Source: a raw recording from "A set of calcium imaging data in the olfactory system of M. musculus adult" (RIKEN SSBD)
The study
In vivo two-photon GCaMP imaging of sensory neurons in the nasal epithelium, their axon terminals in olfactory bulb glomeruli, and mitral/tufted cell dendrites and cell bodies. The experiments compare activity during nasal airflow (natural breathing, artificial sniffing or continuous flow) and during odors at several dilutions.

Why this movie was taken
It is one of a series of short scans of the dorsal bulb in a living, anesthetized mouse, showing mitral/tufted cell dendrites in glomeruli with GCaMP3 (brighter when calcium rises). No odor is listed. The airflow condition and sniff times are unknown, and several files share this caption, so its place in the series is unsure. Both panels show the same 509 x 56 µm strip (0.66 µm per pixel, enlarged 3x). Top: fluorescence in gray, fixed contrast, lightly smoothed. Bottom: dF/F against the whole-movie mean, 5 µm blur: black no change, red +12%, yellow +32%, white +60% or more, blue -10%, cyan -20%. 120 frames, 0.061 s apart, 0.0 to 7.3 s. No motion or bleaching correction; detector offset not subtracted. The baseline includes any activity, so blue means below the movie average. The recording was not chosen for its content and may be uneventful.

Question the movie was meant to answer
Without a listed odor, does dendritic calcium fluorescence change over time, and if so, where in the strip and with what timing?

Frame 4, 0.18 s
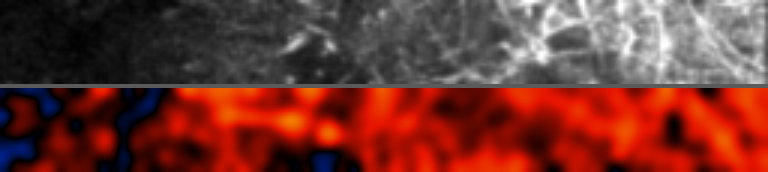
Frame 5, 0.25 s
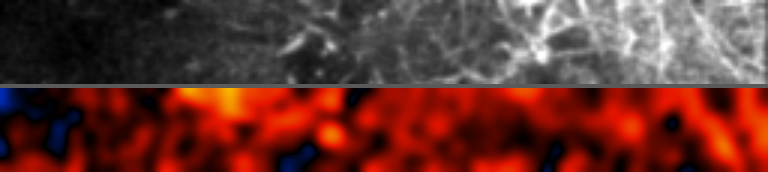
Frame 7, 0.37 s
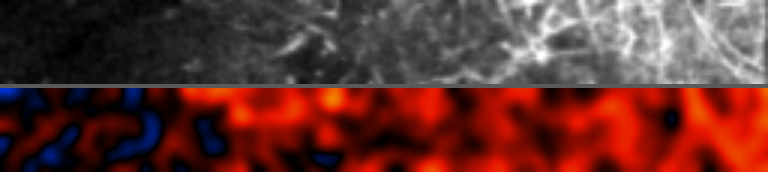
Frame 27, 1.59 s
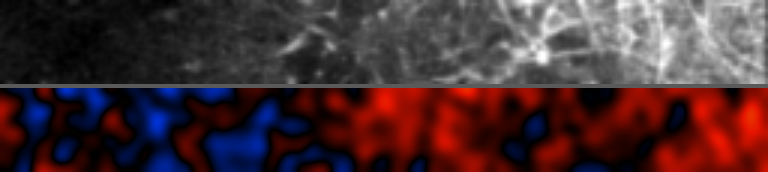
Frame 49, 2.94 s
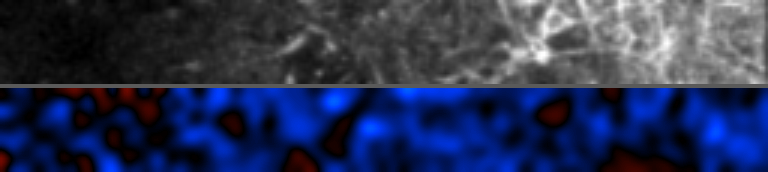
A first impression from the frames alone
Sparse-neuropil rises all fall midway between dense-dendrite crests, and a weak antiphase rhythm may underlie them. Frames: the sparse neuropil rises near 0.25, 1.75, 4.26 and 6.13 s. The neighbouring dense crests are at 0.06/0.43, 1.59/1.96, 4.11/4.48 and 5.95/6.38 s, so each rise sits close to halfway. The opening rise is a fourth case not counted in the summary. The gaps between rises (about 1.5, 2.5 and 1.9 s) are near 4, 7 and 5 cycles of 0.37 s. Between the large rises, the same tissue is often weakly raised in dense troughs (3.93, 4.97, 6.87 s) and lowered at dense crests (2.27, 5.58, 7.05 s), with exceptions at 5.34-5.40 s. Inference: these glomeruli may be driven at the opposite phase of a breath, usually below detection and strongly only on some breaths. Phase diversity of mitral/tufted cells relative to breathing is known. The main rival is axial movement of a tilted surface, which can brighten one end while dimming the other.

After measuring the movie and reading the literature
Occasional calcium rises timed to a neighbouring rhythm
In a mouse smell centre with no listed odor, dim tissue beside rhythmically active nerve-cell branches brightened on a few occasions, each peaking about midway between the neighbours' crests, but an opposite rhythm running between those rises could not be shown.

The key missing tests come first: with no breathing trace, red marker or longer recording of this field, neither breathing nor gating can be proved, and the proposed hidden opposite rhythm was not shown.

Mitral and tufted cells are often paced by breathing without odor, and cells differ in preferred phase. The first reader saw a dim patch brighten midway between crests of brighter neighbouring dendrites.

All four named rises are real: about 5-15%, near 0.25, 1.76, 4.26 and 6.13 s, with the far-left control nearly flat and no unusual image shift. The dense dendrites oscillate at 2.74 Hz. The four peaks fall 141-183 degrees after a dense crest (p 0.006). A search not guided by the first reader found six peaks above 5%, adding 2.15 and 2.52 s. All six lie on the trough side of the dense rhythm.

The onset is less certain. Half-rise follows a crest within 75 degrees in five of six events. In the lower part, the 2.52 s event breaks the clustering (n 4, p 0.23).

The rises are not one tissue. Those at 1.7 and 4.2 s share one map, those at 0.25 and 6.1 s another. One quoted dense crest, at 4.48 s, is barely present.

With events removed, the sparse region has 0.14-0.18% at 2.7 Hz (p 0.3-0.4), and two of nine clean cycles have the predicted sign. An injected 0.5% rhythm would be found almost always in the whole region but only 61% of the time in the lower part. Sub-regions do hint at a late phase (p 0.05 and 0.08), and small peaks lean to the trough side (5 of 6, 6 of 8), but surrogates give p 0.11 and 0.30. A rhythm of 0.3% or less remains possible.

Sister movies give little support. In movie 29, 30 off-rhythm peaks centre at 59 degrees, not antiphase; one of four windows has similar onsets (9 peaks, p 0.002), but it was chosen afterwards and carries a continuous lagged rhythm. Movie 74 shows no clustering (9 peaks).

Processing is unlikely to create the rises, since both panels show them. It can affect their timing: frames are 60 degrees apart, the filter fills weak cycles, the baseline is the movie mean, and the first event sits on a falling start. Part of the dense rhythm may be motion.

The best reading is a few local events in two territories, timed by a shared, probably respiratory, rhythm. Chance alignment is the main rival. Phase diversity without odor is known (PMC7378796); only the intermittent single-cycle form in this strip is new to the papers opened. The likely source paper could not be read.

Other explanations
1. Spontaneous bursts aligned by chance, about 22%. For: 4-6 events, post-hoc tests, weak repeat. Against: p 0.003-0.006 for the named events against random times; 6 of 6 on the trough side.
2. Continuous weak antiphase drive (first reader), about 15%. For: sub-region lags at p 0.05-0.08, small peaks on the trough side 5 of 6 and 6 of 8. Against: surrogate p 0.11 and 0.30, whole region null (p 0.32-0.40), antiphase sign in 2 of 9 clean cycles, 0.5% well powered for the whole region. A rhythm of 0.3% or less, or 0.5% in the lower part, is not excluded.
3. Axial or lateral motion, about 7%. For: the dense rhythm correlates with sub-pixel x shift (r 0.4-0.6), so part of that rhythm may be motion; no red channel. Against, for the events: mean shift no more than 0.11 display pixel (about 0.07 um), sharpness within 1.4 SD, sparse traces uncorrelated with shift (|r| <= 0.2), territories differ between events. Pure axial movement is not directly measured.
4. Display or noise artefact, under 1%: grey panel shows the same.

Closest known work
Nearest opened: PMC7378796 (passages read). Two-photon GCaMP6f of mitral/tufted cells and sensory terminals without odor; in anesthetized mice tufted cells lock sharply to the sniff, mitral cells peak over broad later times. Same: odor-free locking and phase diversity. Left as new: single-cycle, intermittent events in dendritic territory that shows little continuous rhythm.
PMC3432043 (passages read): anesthetized rat mitral/tufted cells; 12 of 36 show a slow respiration-related membrane rhythm without odor, with positive, negative and non-synchronized types described. Differs: intracellular, single cells.
PMC13116878 (passages read): glomerulus-specific basal activity, mostly reduced by anesthesia. Differs: activity level, not phase.
PMC5179112 (abstract only): odor-free activity synchronizes with respiration.

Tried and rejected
Coherence with events removed and surrogates; lagged cross-correlation; crest-trough contrast and per-cycle sign; small-peak phases outside the events: none shows a reliable antiphase rhythm, though sub-region hints exist. Motion, focus and repeated frames: no repeated frames, no shift that explains the events. Suppressed dense crests after events: small at 4.11, 4.48 and 6.38 s but normal at 1.96 s, not pursued. General repeat in movies 29 and 74: not found. Strict onset gating: 5 of 6 events, weakened by the 2.52 s event.

